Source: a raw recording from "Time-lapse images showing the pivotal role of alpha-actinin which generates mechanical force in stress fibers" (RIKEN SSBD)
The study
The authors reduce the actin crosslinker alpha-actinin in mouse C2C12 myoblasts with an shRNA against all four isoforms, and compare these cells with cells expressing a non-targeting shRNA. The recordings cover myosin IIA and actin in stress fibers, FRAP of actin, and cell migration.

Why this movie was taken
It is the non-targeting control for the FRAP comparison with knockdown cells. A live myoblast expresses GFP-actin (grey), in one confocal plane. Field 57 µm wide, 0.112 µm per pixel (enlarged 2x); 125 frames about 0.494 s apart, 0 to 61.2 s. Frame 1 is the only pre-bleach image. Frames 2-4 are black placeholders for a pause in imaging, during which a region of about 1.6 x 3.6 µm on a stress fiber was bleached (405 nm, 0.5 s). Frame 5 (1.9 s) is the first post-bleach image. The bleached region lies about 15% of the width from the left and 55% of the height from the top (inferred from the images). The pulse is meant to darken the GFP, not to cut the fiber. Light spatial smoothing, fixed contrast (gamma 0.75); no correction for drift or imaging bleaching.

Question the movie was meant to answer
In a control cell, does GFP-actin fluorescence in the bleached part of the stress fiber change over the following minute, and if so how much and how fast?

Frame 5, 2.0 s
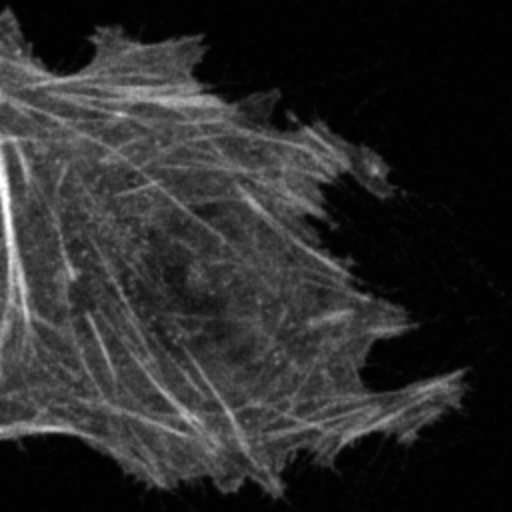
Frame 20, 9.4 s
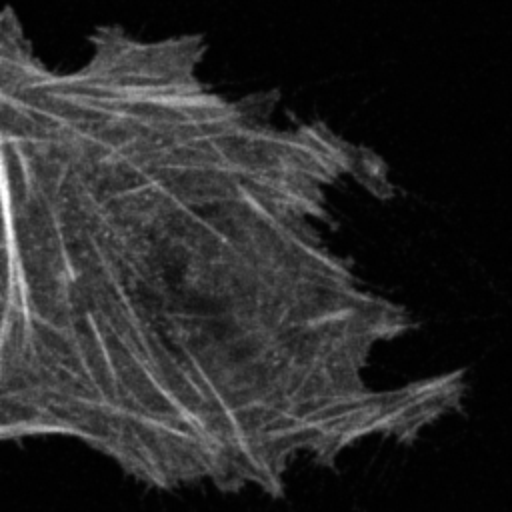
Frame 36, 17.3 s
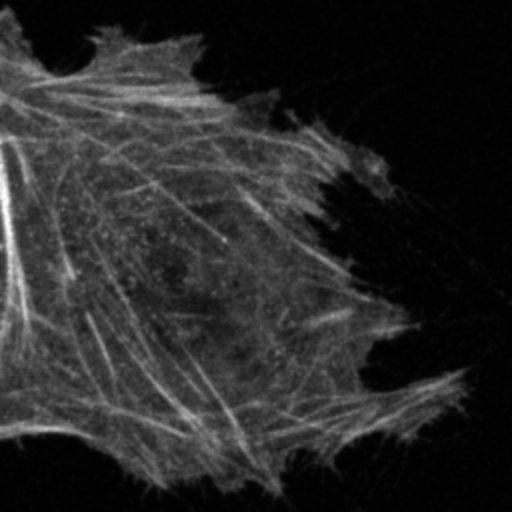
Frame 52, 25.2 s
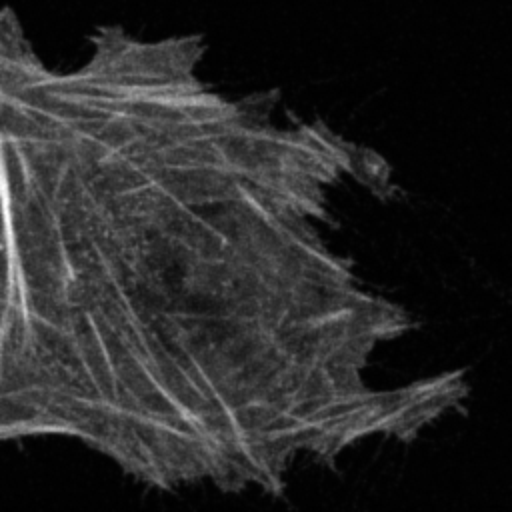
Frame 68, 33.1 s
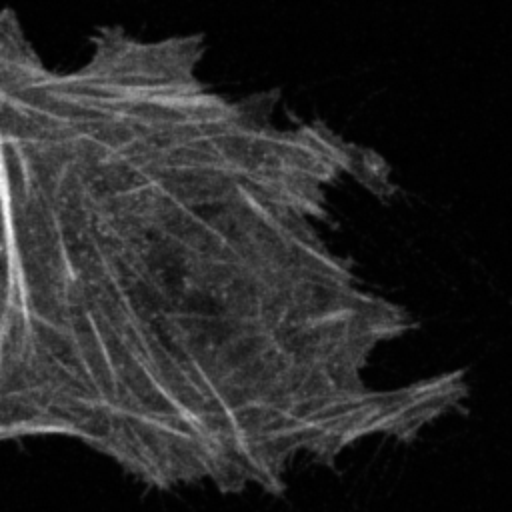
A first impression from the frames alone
Most of the apparent stress-fiber FRAP recovery comes from diffuse or meshwork actin, not from the bundle. Seen and measured in the notes: signal on the fiber path rises from 16% to about 40% of its pre-bleach level, while no clear fiber line returns by 61 s. About two thirds of the gain is haze. The bleach also darkened a wider patch than the fiber. Inference: a plain region-of-interest FRAP curve would give a half-time near 12 s that mainly describes the haze. If alpha-actinin knockdown changed the meshwork or the haze-to-fiber ratio, the curves could differ without any change in bundle turnover, or a real change in the bundle could be hidden.

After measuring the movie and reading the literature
Haze supplies over half the bleached fiber's recovery
In the one control cell filmed (1 of 1), more than half of the light that returns to a bleached actin cable within a minute comes from the dim actin around it, while in the one knockdown cell (0 of 1) most of it returns to the cable itself.

What speaks against a wide claim comes first. There is one control cell and one knockdown cell. The effect is present in 1 of 1 control and absent in 1 of 1 knockdown. What the haze consists of could not be tested, because no fiber-free region was bleached. The source paper could not be opened.

A stress fiber is a dense actin bundle lying in a dimmer surround, and a bleached box contains both. In the control, the fiber path rises from 17% to 39% of its pre-bleach brightness with a half-time of 12 s. The haze beside it goes from 56% to 90%. The fiber's contrast above the haze reaches only 9-11%.

Haze supplies 56% of the path gain by the first flank choice. Across 330 two-sided flank pairs it supplies 58-67%, and 58-82% by a fit that needs no flanks. Contrary readings exist: left flanks alone give as little as 39%, and data without bleaching correction 45%. An artificial 25% return of the fiber would have been seen. A faint line probably does return.

The part about timing is not supported here. Haze and contrast have indistinguishable half-times, and the haze share is about the same early and late. A whole-box curve therefore misstates how much the bundle recovers; that it misstates how fast is not shown.

In the knockdown, haze supplies only 14-17%, and contrast returns to 27% with a half-time near 33 s. One gap edge slides in by 0.34 um, so transport may add to exchange. Frame 1 of that fiber is saturated, and it is thicker. No knockdown effect can be claimed.

Could the data processing produce this? It is a single confocal plane, with no projection. A thick optical section lets out-of-focus light into the box, and that is part of what 'haze' means here. Smoothing mixes fiber and flank slightly, which raises the haze estimate; the shape fit limits this. Clipping matters mainly for the knockdown. Gamma changes the share by one point. The bleaching correction changes it by 11 points. One minute is too short to see the bundle's own recovery.

Best explanation: a surround that refills within a minute and a slowly exchanging bundle. Nearest opened paper is PMC9639824, on minutes-long actin exchange in stress fibers and misleading fixed-region curves; spines show mixed pools too. Left as new is only the size of the haze share in this cell. Meshwork, soluble actin and pulse damage to the fiber remain untested. It is a useful caution of a familiar kind.

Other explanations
1. Bundle turnover dominates, flanks mislead. For: left flanks alone give a share down to 39%, uncorrected data 45%. Against: two-sided and flank-free estimates 58-82%, and an injected 25% return is detected. About 10%.
2. Reversible GFP photoswitching, which acts over seconds. It should lift the fiber in proportion to its brightness; contrast stays near zero in the first seconds. Any part finished before frame 5 is invisible. Unbleached stretches drop about 10-14% at frames 5-7 and regain 1% of scale, so a small effect is possible. About 5% as main cause.
3. Sliding of unbleached fiber into the gap. Control net shift <0.5 px; knockdown one edge moves in 3.0 px, 0.34 um, so it may add to that movie's recovery. About 2% for the control.
4. Imaging bleaching, drift, gamma, smoothing. The cell loses 23%; correcting it changes the share from 45% to 56%, so it matters. Gamma changes it by 1 point, drift is negligible. About 5%.
5. The pulse damaged the fiber and slowed re-entry. Stationary ends argue against release; damage itself is untested. About 10%; it would leave the haze share true but make the bundle look too slow.

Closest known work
Nearest opened: PMC9639824 (passages), beta-actin FRAP in single stress fibers. Same: bundle actin exchanges over minutes (~5 min cited), recovers uniformly, and a fixed-region curve can mislead. Differs: its confounder is advection; curves average the bleached area over pre-bleach, with no haze subtraction in the passages read. Left as new: a measured haze share in one C2C12 control cell, and the opposite in one knockdown cell.
PMC4122166 (passages): fast and stable actin pools in spine FRAP; one set gave a dynamic half-time of 9.5 s. Same: two pools in one GFP-actin curve. Differs: spines, separated by time and not by position.
PMC4169462 (passages): photoswitching can inflate the fast FRAP fraction. Differs: optical cause.
PMC11347286 (passages): flow after alpha-actinin depletion; relevant only to the knockdown gap.
PMC9536589, PMC4446327 (abstracts only): FRAP of filaments; normalization.
Not readable: PMC9958379; PMC6139541, alpha-actinin-4 permits actin turnover.

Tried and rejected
Different half-times for haze and bundle in the control: 12.0 and 11.1 s, overlapping. Single-flank haze half-times scatter from 9 to 20 s (0.6 s on a neighboring feature that hardly recovers).
Haze first, bundle later: not in the control (share 0.53 early, 0.58 late); in the knockdown 0.41 early, 0.04 late.
'Two thirds' as a fixed number: 56-82% by method, 39-81% with single flanks.
A rule for the dataset: 0 of 1 in the knockdown.
No line at all: a faint one probably returns.
Entry from the fiber ends: returns of 0.023, 0.042 and 0.035 in three segments show no end-inward front.
Corrected from the first draft: control gap edges do not always move <0.5 px; one shows a passing 0.9 px shift. A first run of the last test failed on syntax and was repeated.

